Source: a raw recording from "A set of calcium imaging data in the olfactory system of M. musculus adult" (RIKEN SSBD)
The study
In vivo two-photon GCaMP imaging of the adult mouse olfactory system (sensory neuron cell bodies, their axon terminals in glomeruli, and mitral/tufted cells), comparing activity during nasal airflow and during odors at several dilutions.

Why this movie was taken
It is one trial of a concentration series that includes amyl acetate, ethyl hexanoate and a blank. A living, tracheotomized mouse receives artificial sniffing, one cycle per 0.6 s (inferred). Odor: amyl acetate 1:8100 (inferred from the file label). GCaMP3 reports calcium in mitral/tufted cells, probably their dendrites in glomeruli (inferred). Both panels show the same 509 x 24 µm strip, 0.66 µm per pixel. Top: gray fluorescence, lightly smoothed. Bottom: dF/F against the 48-53 s mean, blurred by 4 µm; black no change, red +30%, yellow +80%, white +150% or more, blue -25%, cyan -50%. 207 frames, 0.106 s apart, each the mean of 3 scans, cover 48.0-69.8 s of a 73 s recording. Stimulus times are not recorded; odor onset at about 55 s is inferred from other trials of the series, and its end is unknown. Motion and bleaching are not corrected, so drift or focus change can also alter the colors.

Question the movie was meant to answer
Does mitral/tufted cell calcium change during this odor dilution and with the sniff cycle and, if so, where, when and in which direction?

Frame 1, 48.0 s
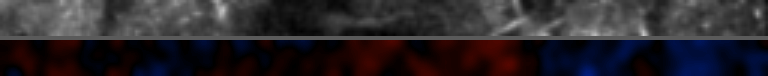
Mitral and tufted cells, the output neurons of the olfactory bulb, are at pre-odor baseline here, each presumably sending an apical dendritic tuft into one glomerulus. There, sensory axons sharing one odorant receptor release glutamate onto the tufts, while periglomerular and short-axon cells provide inhibition, so input can raise or lower output-cell calcium. GCaMP3 reports that calcium but lags and smooths spiking. Resting fluorescence shows finely mottled patches, probably tuft neuropil of several neighbouring glomeruli, separated by darker gaps. A broad dim stretch crossed by a faint process is probably more tuft neuropil lying partly out of focus, because it responds strongly in the trial labelled blank; it is not a cell-free reference. Thin bright strands beside one patch are probably dendrites.

Artificial sniffing should already be drawing clean air through the nose. From other work, odorless airflow entrains sensory neurons, at least partly through mechanosensation, and so paces the bulb (PMC7378796). The experiment asks whether dilute amyl acetate adds to, suppresses or retimes that activity.

Calcium now sits near its reference mean: slightly high in the dim stretch, slightly low in the patches toward the other end. These modest differences could reflect sniff phase, spontaneous activity or slight tissue movement. One frame cannot separate them.

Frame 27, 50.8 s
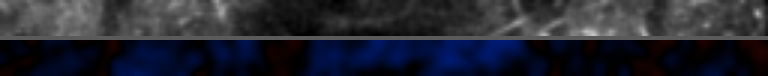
The output cells are still at pre-odor baseline, but nearly every tuft patch already rises and falls once per sniff. Between 48.0 and 50.8 s calcium swings about 5-7% above and below its mean with a period of 0.6 s, for example high near 48.7, 49.4, 50.0 and 50.5 s and low between. Airflow-driven sensory input at each inhalation would do this, and the blank trial of the same field has the same rhythm.

The glomeruli keep slightly different times. The dim stretch leads, the patches before it follow by about 0.05-0.1 s, and the patch beside the bright strands comes last, nearly 0.15 s after the dim stretch. That is why at 49.4 s the patch beyond the first dark gap is high while the one beside the strands is still low. Tufts sharing a glomerulus receive common input, and different receptors, airflow exposure or local inhibition could set different phases.

No matching sideways movement accompanies the rhythm, and a single tissue movement would not readily stagger the patches, although small focus movement cannot be excluded. A convincing odor response must exceed these swings or break their rhythm.

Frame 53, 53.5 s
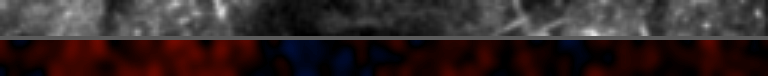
The mitral and tufted cells are still at pre-odor baseline, and the sniff rhythm continues without a sustained rise. Between 50.9 and 53.5 s most tuft patches peak near 51.2, 51.7, 52.4 and 53.0 s and fall below their mean between, at 50.9, 51.5, 52.1, 52.7 and 53.3 s. The 0.6 s spacing is that of the artificial sniff, so airflow-driven sensory input is the likely pacemaker.

The glomeruli are not simply in step. The patch beside the bright strands again lags the others: it reaches about 10% above its mean near 51.8 s, its largest swing so far, and is only near its mean at 52.1 s while its neighbour across the dark gap is already about 8% low. Different airflow drive, receptor tuning or local inhibition could explain this.

The dim stretch swings too, slightly ahead of the rest. It probably contains tufts of its own, so its rhythm need not mean tissue movement, although slight focus change may add to it. Because the swings are the same size as before, the rise at 53.5 s is another sniff-timed high and not an odor response.

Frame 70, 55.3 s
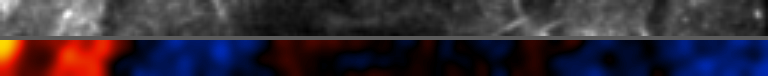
The output cells in the outermost patch break out of the sniff rhythm with the first candidate odor response. Between 55.0 and 55.3 s its inner tufts go from slightly low to about 30% above baseline, and its far edge to about 40%, locally about 75%. Both stop at the dark gap, as expected if sensory axons are releasing glutamate in that glomerulus. The two hot spots probably belong to different units: in the trial labelled blank the inner tufts rise about as much at the same moment, whereas the far edge barely does. Only the far-edge rise is therefore a good candidate for amyl acetate itself; solvent, trace odor or a change in flow could drive the inner tufts.

Before this, calcium alternated high (53.6, 54.1, 54.7 s) and low (53.9, 54.5, 55.0 s), still at one cycle per sniff.

At 55.3 s, when another high was due, the second patch and the far end are instead about 10% low, below their usual troughs. In the blank both still reach about their baseline or slightly above it. Early inhibition between glomeruli is plausible, but one missed beat is not proof.

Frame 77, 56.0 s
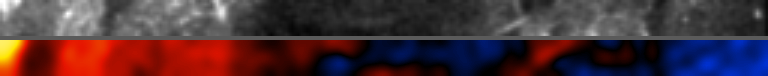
The response now outlasts a sniff cycle and recruits a second glomerular patch, while other glomeruli fall silent. The outermost tufts hold their calcium, dip slightly near 55.5-55.6 s and then rise again, the far edge to about 60%, locally about 100%, by 55.8-56.0 s. Fresh sensory input at the next inhalation, added before the calcium has cleared, would explain this.

Across the dark gap, the neighbouring tufts stay about 10% low until 55.4 s, cross baseline at about 55.6 s and reach about 20% by 56.0 s. They start roughly a third of a second after the outermost tufts, perhaps because their receptors bind amyl acetate more weakly, or because early inhibition held them back. In the blank trial this patch keeps its ordinary rhythm, so its rise is probably due to the odor.

The far-end patch sinks to about 13% below baseline and the patch beside the bright strands sits just below it, and both stop oscillating with the sniff. In the blank both keep a clear rhythm through these seconds. A drift in brightness alone would not erase the beat, so suppression of airflow-driven activity is likely, by interglomerular inhibition or by reduced sensory drive.

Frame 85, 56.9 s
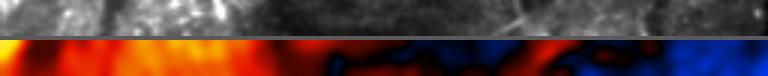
The second glomerular patch now becomes the more widely active of the two, and its calcium builds in steps. Its tufts climb from about 20% above baseline at 56.1 s to nearly 40% at 56.3-56.4 s, slip to about 30% at 56.5-56.6 s, then jump to 55-60% by 56.8 s. That spacing is close to one sniff, so each inhalation probably adds sensory input before GCaMP3 has decayed.

The outermost tufts keep different time. Their inner part peaks near 44% at 56.5-56.6 s and falls to about 26% by 56.8 s, just as their neighbours jump. Opposite changes across one dark gap argue against shared movement and suggest that the second glomerulus now peaks about half a cycle away in each sniff. Weaker receptor binding or early inhibition could cause that delay.

The rise also reaches the margin of the dim stretch, perhaps through bordering dendrites or out-of-focus tufts. The far end stays about 14% low and, like the patch beside the bright strands, almost without sniff rhythm, as expected if its airflow-driven activity is suppressed. A narrow oblique band near the bright strands rises gradually to about 15%; the blank trial shows a similar rise, so it need not be due to amyl acetate, and slight displacement also remains possible.

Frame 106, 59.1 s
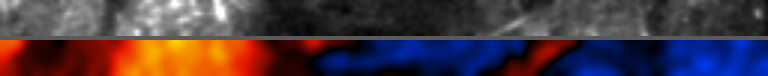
The two responding glomeruli now diverge: the second patch holds its response while the outermost tufts fade. From 56.9 to 59.1 s the second patch swings once per sniff between about 40% and 60% above baseline with no downward trend, whereas the outermost patch's inner tufts sink from roughly 35-40% to 10-15%. This decline is stepped, with partial rebounds near 57.6, 58.3 and 58.9 s, so sniff-timed input continues but adds less each time. Receptor adaptation, weaker transmitter release or growing inhibition could cause this. The far-edge tufts fade less, supporting two adjoining units.

The two alternate beat for beat: the second patch peaks near 57.4, 58.1 and 58.6 s and is high again at 59.1 s, when the outermost tufts are low. Before odor they rose together, so the odor has shifted the second patch's firing by roughly half a sniff cycle. In the blank trial its phase does not shift.

The patch beside the bright strands sinks to about 9% below baseline and the far end stays about 15% low, both almost without rhythm. The dim stretch slips about 5-8% below baseline with its rhythm weakened, so suppression may reach it too, although focus drift or bleaching could add to these slow declines.

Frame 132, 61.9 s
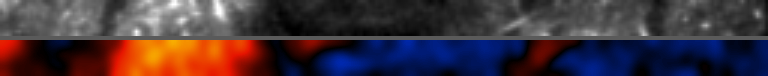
The second glomerular patch sustains its odor response almost to the end of this interval, while the outermost tufts keep fading. Its calcium beats once per sniff between about 40% and 60-65% above baseline, peaking near 59.2, 59.9, 60.4, 61.0 and 61.7 s; the last peak is as high as any, so this glomerulus hardly adapts. From 61.7 to 61.9 s it falls from about 65% to just under 50%, an ordinary sniff-timed fall so far. The outermost tufts alternate with it, with small highs near 60.1, 60.7 and 61.2 s. By 61.9 s their inner part is only about 5% above baseline and the far edge about 15%. Continued adaptation, inhibition or the end of the odor could explain this loss.

The far-end patch stays about 15% low and almost without rhythm until 61.0 s, then eases to about 12% and rises to about 6% low by 61.9 s. The patch beside the bright strands goes from about 13% to 8% low over the last few tenths of a second. The dim stretch stays about 10% low, so bleaching or a uniform focus change cannot explain this recovery. Waning suppression fits best, but small bright spots in the far end also sharpen, so local focus movement could contribute.

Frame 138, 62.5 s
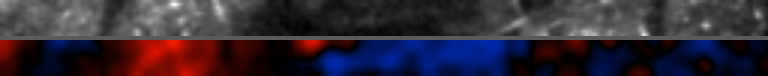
The second glomerular patch is now losing its odor response quickly: its tufts stay near 45% above baseline at 62.0-62.1 s, then fall smoothly to about 35% by 62.3 s and just under 20% by 62.5 s. The high due one sniff after 61.7 s, near 62.3 s, does not come. Its margin toward the dim stretch drops nearly to baseline and the bright strands there fade, leaving the core highest. Sensory input has probably weakened, so calcium is being cleared faster than inhalations replace it. Odor ending, adaptation or inhibition could each do this. The outermost tufts show only small swings around baseline, with about 10% residual elevation at the far edge.

As this response fails, the silenced glomeruli resume their sniff rhythm. The patch beside the bright strands returns to about baseline at 62.0 and 62.5 s and dips to 9% low between, and the far end does the same from about 3-6% to 11% low. Recovery at the same moment in both suggests release from suppression. The far-end spots blur and sharpen with the swing, so sniff-linked focus movement may add to it. The dim stretch stays low throughout, with small swings of its own.

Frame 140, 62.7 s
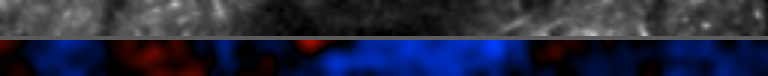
The second glomerular patch has now lost most of its odor response: its tufts fall from just under 20% above baseline to about 11% at 62.6 s and 5% by 62.7 s. Calcium is probably being pumped out with little fresh input, and because GCaMP3 lags, the synaptic drive would have weakened before this drop. The core fades last, while the margin by the bright strands slips slightly below baseline.

The outermost tufts now fall with their neighbours instead of opposing them: the inner ones go about 7% low and the far edge loses most of its residual elevation. The dim stretch and far end also darken, and all of these are entering the low phase of the ordinary sniff cycle. The shared dip therefore says little by itself about the odor, whereas the second patch's fall carries on through both phases of the cycle and needs a loss of drive. The slight undershoots do not establish inhibition, and 0.2 s is too short to exclude a rebound at the next inhalation.

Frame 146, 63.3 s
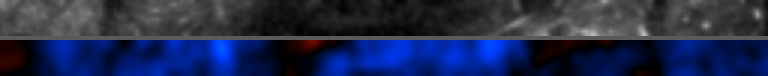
The second glomerular patch has now lost its odor response and dropped below its pre-odor level. Its tufts go from about 5% above baseline at 62.7 s, through baseline near 62.9 s, to roughly 10-12% below by 63.3 s, in one smooth fall. No sniff-timed rebound comes within a full cycle. Sensory input has probably stopped refilling calcium, as expected if the odor has ended.

Other tufts still beat with the sniff: the outermost far edge, the far end and the patch beyond the dim stretch are higher near 63.0-63.2 s and lower on either side. The last of these returns nearly to baseline about 0.6 s after its 62.5 s high. The dim stretch shares the swing slightly earlier, as expected if it contains tufts of its own, though small focus movement may contribute.

The undershoot could reflect post-odor inhibition, reduced spontaneous firing or sensory axons that pause after the odor. The missing rhythm favors a real loss of activity. It is deepest, about 20% on average, along a strand at the patch margin, where local focus could also contribute.

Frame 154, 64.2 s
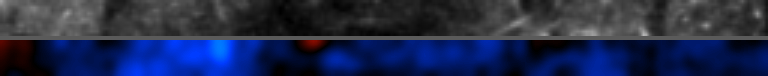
The second glomerular patch sinks further below its pre-odor level, and the undershoot is now broad rather than mainly at its marginal strand. Its tufts go from about 12% below baseline at 63.3 s to roughly 20% by 64.1-64.2 s, with the strand lowest at about 27-30%. They also no longer beat with the sniff, although the same patch swung by several percent before odor.

The other tufts keep that beat. The outermost patch, the patch beyond the dim stretch and the far end rise slightly near 63.7-63.8 s, about 0.6 s after their last high, then dip by 64.0-64.1 s. The dim stretch does so a little earlier.

Because the strongest responder alone both keeps falling and loses its rhythm, uniform bleaching or focus drift is a poor explanation. Post-odor inhibition, perhaps through periglomerular cells recruited by the response, or a pause in its sensory input is plausible; the movie cannot tell these apart. The patch's fine texture softens, as expected when its brightest dendrites lose calcium, though a small local focus change could contribute.

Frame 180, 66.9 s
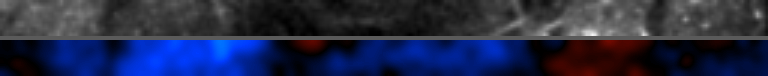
The tuft patch beyond the dim stretch, beside the bright strands, now swings more strongly with each sniff after the odor response has gone. It is still about 10% low at 64.2 and 64.7 s, then peaks about 11-18% above baseline near 65.1, 65.6, 66.1 and 66.8 s and returns almost to baseline between, so this is a series of larger sniff-timed beats and not one sustained rise. The far end and dim stretch beat at the same rate but stay below or near baseline, so a whole-field movement is a poor explanation. Release from suppression could produce such a rebound, since this patch lost its rhythm during the response. However, the blank trial contains single beats here as large, so spontaneous fluctuation is possible. Adjacent strands and spots brighten too, as expected for active dendrites, though a local focus shift could contribute.

The second glomerular patch stops falling and holds about 20-25% below baseline, its marginal strand still lowest and its sniff rhythm nearly absent. This plateau, over three seconds after it fell below baseline, fits prolonged inhibition or reduced sensory drive better than displacement, which would lower brightness without necessarily removing the beat.

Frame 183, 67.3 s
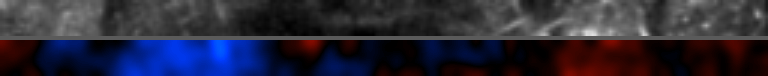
The output cells go through one more sniff-timed swing, while the second glomerular patch stays suppressed. Calcium in the patch beside the bright strands falls from about 12% above baseline at 66.9 s to near it by 67.0-67.1 s, then returns to about 7% by 67.3 s, still rising. The far-end tufts also dip, to about 7% low, then rise just above baseline, and the outermost edge rises modestly. This continues the airflow-paced rhythm, although less than one full cycle is seen here.

The dim stretch goes from about 9% low to near baseline by 67.3 s, a little ahead of the patch beside the strands. It probably carries tuft signal of its own, so this order fits different sniff phases, though slight focus movement cannot be excluded.

The second patch joins in only weakly, from about 22% to 18% below baseline, with its marginal strand lowest. Persistent inhibition or reduced sensory drive would both lower its calcium and blunt its sniff-driven beat.

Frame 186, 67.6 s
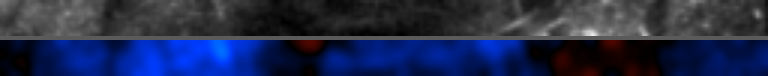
The output cells now enter the falling half of the sniff cycle, which brings most of them back toward a trough about 0.6 s after the one at 67.0-67.1 s. That spacing matches one sniff, so airflow-paced input continues after the odor response, though the lowest point may still lie ahead.

The tufts do not all fall together. The far end and the dim stretch begin to decline by 67.4 s, while the patch beside the bright strands still rises, to about 12% above baseline, before falling to roughly 2% by 67.6 s. A later sniff phase or slower calcium clearance there could explain this lag, which pure whole-field movement would not readily produce. The same patch lagged before odor too, so the delay is probably a lasting property of its glomerulus.

The dim stretch falls to about 11% below baseline, most where it meets an oblique strand, so slight focus change may contribute there. The second glomerular patch barely changes, from about 19% to 22% low, consistent with continued suppression.

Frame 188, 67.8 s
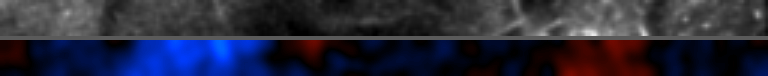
The output cells turn from the trough into the next rise, completing the full cycle that was still open. In the patch beside the bright strands, calcium slips to baseline at 67.7 s, then climbs to about 8% above it by 67.8 s, still rising. Its low comes about 0.6 s after the one at 67.0-67.1 s, as expected if airflow at each sniff still drives sensory input. The outermost edge also rises slightly above baseline, and the far end returns most of the way to it.

The dim stretch already recovers at 67.7 s, while that patch is still falling. This repeats the patch's lag, by only about 0.1 s but in the same order as in earlier cycles. The dim stretch regains most where it meets the oblique strand, whose junction also changes outline, so sniff-linked movement may contribute there.

The second glomerular patch recovers slightly near the dark gap, but its core stays about 20% low and its marginal strand lower. Suppression therefore persists, with only weak sniff-timed change.

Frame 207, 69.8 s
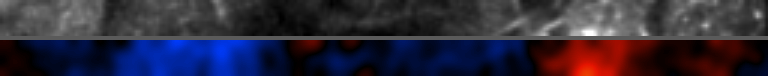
The tufts beside the bright strands keep beating strongly with each sniff to the end of the movie. Their calcium peaks about 13-18% above baseline near 68.0, 68.6, 69.2-69.3 and 69.8 s, reaching about 30% in the core, and drops almost to baseline between, near 68.3, 69.0 and 69.5 s. The 0.6 s spacing means airflow still paces sensory input here. Release from suppression or greater excitability could enlarge each swing, though spontaneous variation remains possible.

The far-end tufts share these beats and now peak slightly above baseline. The dim stretch beats too, but about 0.1 s earlier, so it is already falling at 69.8 s when the patch is high. A single whole-field movement would not readily give these different phases, although local focus shifts could still add to them.

The second glomerular patch stays about 16-22% low, easing toward 16% at the end, more than six seconds after crossing below baseline. A faint sniff rhythm is returning in it, about a quarter of its pre-odor size. Prolonged inhibition or reduced sensory drive that is slowly lifting fits this best; bleaching or displacement could add to the low level but would not explain the small beat.

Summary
Mitral and tufted cells receive glutamate from receptor-specific sensory axons in each glomerulus, while local interneurons provide inhibition. Before odor (48.0-55.0 s), calcium in every tuft patch swung a few percent once per 0.6 s sniff, each patch at a slightly different phase. From 55.2 s the outermost patch rose: inner tufts to about 30-40%, far edge to about 60% (locally 100%). The patch across the dark gap started about a third of a second later, reached about 20% at 56.0 s, and from 56.8 to 61.7 s beat between about 40% and 60-65% without fading, half a cycle away from the outermost tufts, which faded. Meanwhile the far end fell about 15% and, like the patch beside the bright strands, almost lost its sniff rhythm; both regained it at about 62 s. The second patch fell to baseline by 62.9 s, probably because the odor ended, then stayed about 20% low with little rhythm to 69.8 s. From 65 s the patch beside the strands beat more strongly, peaking at 11-18%.

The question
Largely answered for this trial. Calcium follows the sniff cycle: a 0.60 s period explains 60-90% of pre-odor variance, and the blank shows the same. Rises occur in the outermost patch (55.3 s) and second patch (56.0-62.5 s). The inner outermost tufts rise as much in the blank, so only the far edge and second patch are good candidates for amyl acetate. Decreases occur in the far end (56.0 s) and, after the response, in the second patch (66.9, 69.8 s); loss of rhythm makes drift or bleaching alone unlikely. The second patch's response, its half-cycle shift, its later undershoot and the far-end silencing recur at 1:2700 but not in the blank. Stimulus times, identical repeats and focus correction are missing.

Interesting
1. The second patch moved from beating with the outermost tufts to beating half a cycle away (57.4, 58.1, 59.1 s). I am confident of the shift, not of its cause: receptor affinity or early inhibition could set it. Imaging sensory terminals against recorded airflow would test this.

2. The odor seems to silence airflow-driven activity in non-responding glomeruli (56.0-61.0 s), and the second patch is silenced after its own response (64.2-69.8 s). Confidence in suppression is moderate to high; lateral inhibition and reduced sensory drive remain open. Local GABA-receptor block with terminal imaging would separate them.

3. The trial labelled blank evoked a response in the inner outermost tufts and the dim stretch at the same time as here, so solvent, trace odor or a flow change may contribute. Repeated blanks with clean and solvent-only air would show which. The dim stretch is thus no neutral motion control. The stronger beats beside the strands from 65 s could be rebound, but the blank has single beats as large.

